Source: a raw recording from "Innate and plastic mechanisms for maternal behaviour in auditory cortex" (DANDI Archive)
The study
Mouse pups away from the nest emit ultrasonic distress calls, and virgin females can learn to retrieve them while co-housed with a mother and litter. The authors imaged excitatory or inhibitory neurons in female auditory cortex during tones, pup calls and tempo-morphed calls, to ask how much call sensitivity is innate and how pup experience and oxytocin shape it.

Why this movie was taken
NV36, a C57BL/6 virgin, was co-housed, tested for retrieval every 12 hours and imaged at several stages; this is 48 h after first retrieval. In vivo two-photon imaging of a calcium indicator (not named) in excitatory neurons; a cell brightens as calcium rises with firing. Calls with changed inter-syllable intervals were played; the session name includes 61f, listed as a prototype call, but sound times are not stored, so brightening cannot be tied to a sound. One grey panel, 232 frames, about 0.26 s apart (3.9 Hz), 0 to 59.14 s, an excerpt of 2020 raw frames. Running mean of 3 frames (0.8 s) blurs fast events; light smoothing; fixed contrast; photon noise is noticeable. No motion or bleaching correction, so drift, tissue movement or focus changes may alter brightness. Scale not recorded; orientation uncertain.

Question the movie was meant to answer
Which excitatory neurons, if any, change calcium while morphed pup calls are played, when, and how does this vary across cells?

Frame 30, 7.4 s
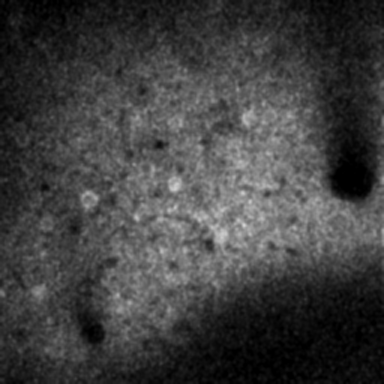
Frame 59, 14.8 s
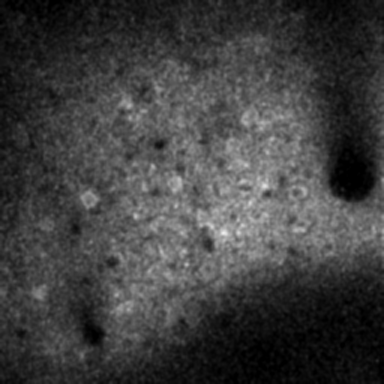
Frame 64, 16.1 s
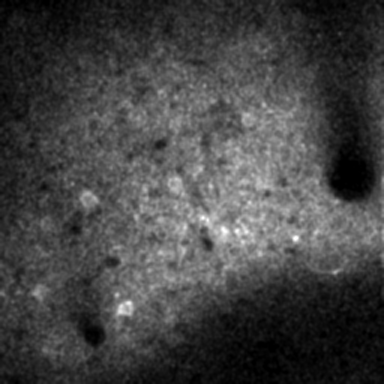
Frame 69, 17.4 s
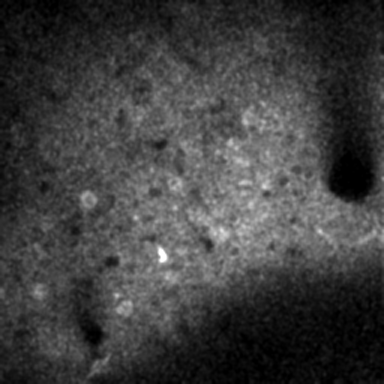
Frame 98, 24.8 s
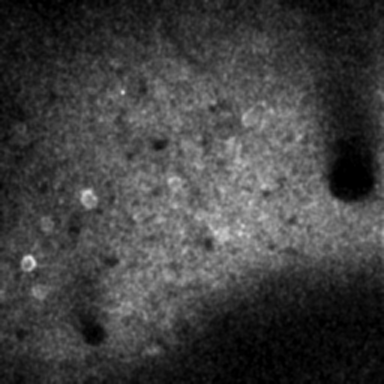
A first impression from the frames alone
One excitatory neuron keeps a roughly 10.3 s rhythm while its response strength swings from saturated to almost nothing. Seen: the same soma lights from about 2.0, 12.0, 32.8, 42.8 and 53.2 s. It saturates on the first, fifth and sixth turns, is about half as strong on the second, and is only a faint ring near 22.5 s. The tissue was still at 12 and 22.5 s, so those drops are not easily blamed on focus. Inference: a fixed clock with graded gain is what a cell tuned among different morphed calls would show, with identity of the call setting gain. Adaptation alone does not fit, because strength recovers fully. Trial-to-trial or arousal gain is the main rival.

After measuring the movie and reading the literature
One auditory neuron keeps 10-second beat across days
In one mouse hearing pup calls, one auditory-cortex neuron flashed every 40 camera frames (about 10 s) with very uneven strength, and what looks like the same neuron, filmed a day earlier, flashed at the same points of the frame count, as expected if calls were played on a fixed schedule.

Auditory cortex neurons often answer a sound strongly on some presentations and barely on others. Three things cannot be tested here: locking to the sound itself, since no sound times are stored; the cause of uneven strength, since there is no stimulus order or record of arousal; and behaviour over the whole recording, since only six turns are supplied. What follows concerns one excitatory cell in one co-housed virgin female.

The cell beside the small vessel brightens on six of six turns and at no other time. Its half-rises lie 40.1 frames (10.27 s) apart, within about one frame of a straight line. Peak dF/F is at least 1.44, then 0.59, 0.18, 0.35, and at least 1.39 and 1.34. The rhythm and uneven strength are real, with limits: strong peaks are clipped by the display, the third response is marginal, and focus may have lowered the fourth. The tissue was still during turns 2 and 3. A three-frame running mean can shift an onset by about a frame but cannot create a 40-frame spacing.

What sets the beat? Onsets fall at multiples of 40 raw frames, plus 0.4 to 2.5. In the same mouse a day earlier the field registers to this one (r=0.66), and the soma at the matching place fires at the same raw phase on six of six turns, four of them complete and clear. One day's phase predicts the other to under one frame. A rhythm of the cell's own should not restart at the same frame numbers. The record's words 'new R3' leave some doubt that it is the same cell. I conclude that this cell is probably paced by the trial, most simply by the call.

What sets the strength is untested. The reader's proposal, call identity, is compatible: the session name lists five numbers and turns five apart are alike, though clipping makes that match weak in the main movie. Against it, strength by trial position differs between days (r=-0.53). Neuropil was higher on the strong turns but highest on weak turn 4, so brain state is neither shown nor excluded. Trial-to-trial variability, common in auditory cortex, explains the swings equally well. Simple run-down does not fit.

The rest of the field argues for caution. Pooled events from 62 regions show no such locking. Searches in three other mice found none, but the same search barely found this cell.

The source paper could not be opened. The nearest work opened already follows sound-responsive neurons across days. What remains is one clean example during co-housing, and a likely 40-frame trial clock with which these two recordings could be folded.

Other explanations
1) Trial-to-trial or arousal gain with locked drive. For: large trial variability is usual in auditory cortex (PMC12685297); neuropil was higher on the strong turns. Against: turn 4 is weak with the largest neuropil rise. About 50%; not separable from tuning with six turns and no stimulus list.
2) Intrinsic slow rhythm. Against: same absolute frame phase on two days at a 40-frame period. About 5%.
3) Motion or focus artefact. For: 0.6 px shift at turn 1 onset. Against: shifts at most 0.9 px, soma-shaped signal with calcium-like decay, still tissue at turns 2 and 3, same behaviour at another field position 24 h earlier. Under 3% for the rhythm; focus may have lowered turn 4.
4) Processing. The 3-frame running mean can move a half-rise by up to about a frame and blunt peaks, but cannot make a 40-frame spacing. Fixed contrast clips strong turns, not weak ones; areas still differ 4- to 25-fold. The excerpt is only six turns, so rhythm outside it is untested. No projection is involved.
5) Adaptation. Not modelled; full strength on turns 5 and 6, 10 s apart, argues against simple run-down.
6) Different cells on the two days. For: the record says '+48 Hours (new R3)', which may mean a new region, and the focal plane differs somewhat. Against: registration r=0.66 and matching neighbouring soma and vessel. About 10%.

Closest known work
Nearest opened: PMC9347310 (passages): L2/3 excitatory neurons of mouse auditory cortex matched across days under two-photon imaging; complex-sound responses more stable than tone responses. Same: a cell re-identified on consecutive days and still responding. Differs: not pup calls or co-housing; sound times known. Left as new: only this one example during co-housing, and a likely 40-frame trial clock for these two files.
PMC7677212 (source; not opened, abstract only through the record): same animals, calls and tuning question; this cell not checked.
PMC12685297 (passages): repeats of the same sound recruit differing ensembles, with high trial-by-trial variability. Same: a likely source of the graded strength. Differs: tones, holographic stimulation.
PMC11538960 (passages): two-photon responses to vocalisation syllables, 10 repeats, analysed after Schiavo 2020. Differs: developing mice, 5 s intervals.
PMC7459331 (passages): sparse neurons bursting reliably to a trained sound. Differs: reliable strength, unlike this cell.
PMC5830453 (passages): pup-call-responsive neurons in mothers respond similarly to different pup calls. Differs: patch recordings.

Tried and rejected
Population fold: 114 events from 62 automatic regions show no 40-frame locking in the main movie (R=0.04, p=0.85); the two other NV36 movies give p about 0.03-0.04 with best periods other than 40.
Per-region fold with cycle-shift null: regions at p<0.01 were 1 of 168 (main; not the target cell), 2 of 106 (15980935), 1 of 93 (15980930), and none in other mice: about chance. The target cell gave p=0.025-0.027; the test ignores absolute phase and the sixth turn.
In 15980935 two further phase-4 candidates failed on inspection.
Strength by trial position does not carry over between days (r=-0.53, n=6), against a shared fixed strength sequence. Turn 1 versus 6 difference ranks 3 of 15 and 1 of 15 pairs (noticed afterwards; main-movie peaks clipped, first 15980935 turn cut). Latency similarity between days r=0.67, n=5: too few.
Unshifted high-pass means of the two days do not correlate (0.01) until the 20 px shift is applied.
15981106 has 3-6 regions clustered at phases 22-32; not followed up, possibly shared motion.
A first fold script returned no output and was rerun as a check.

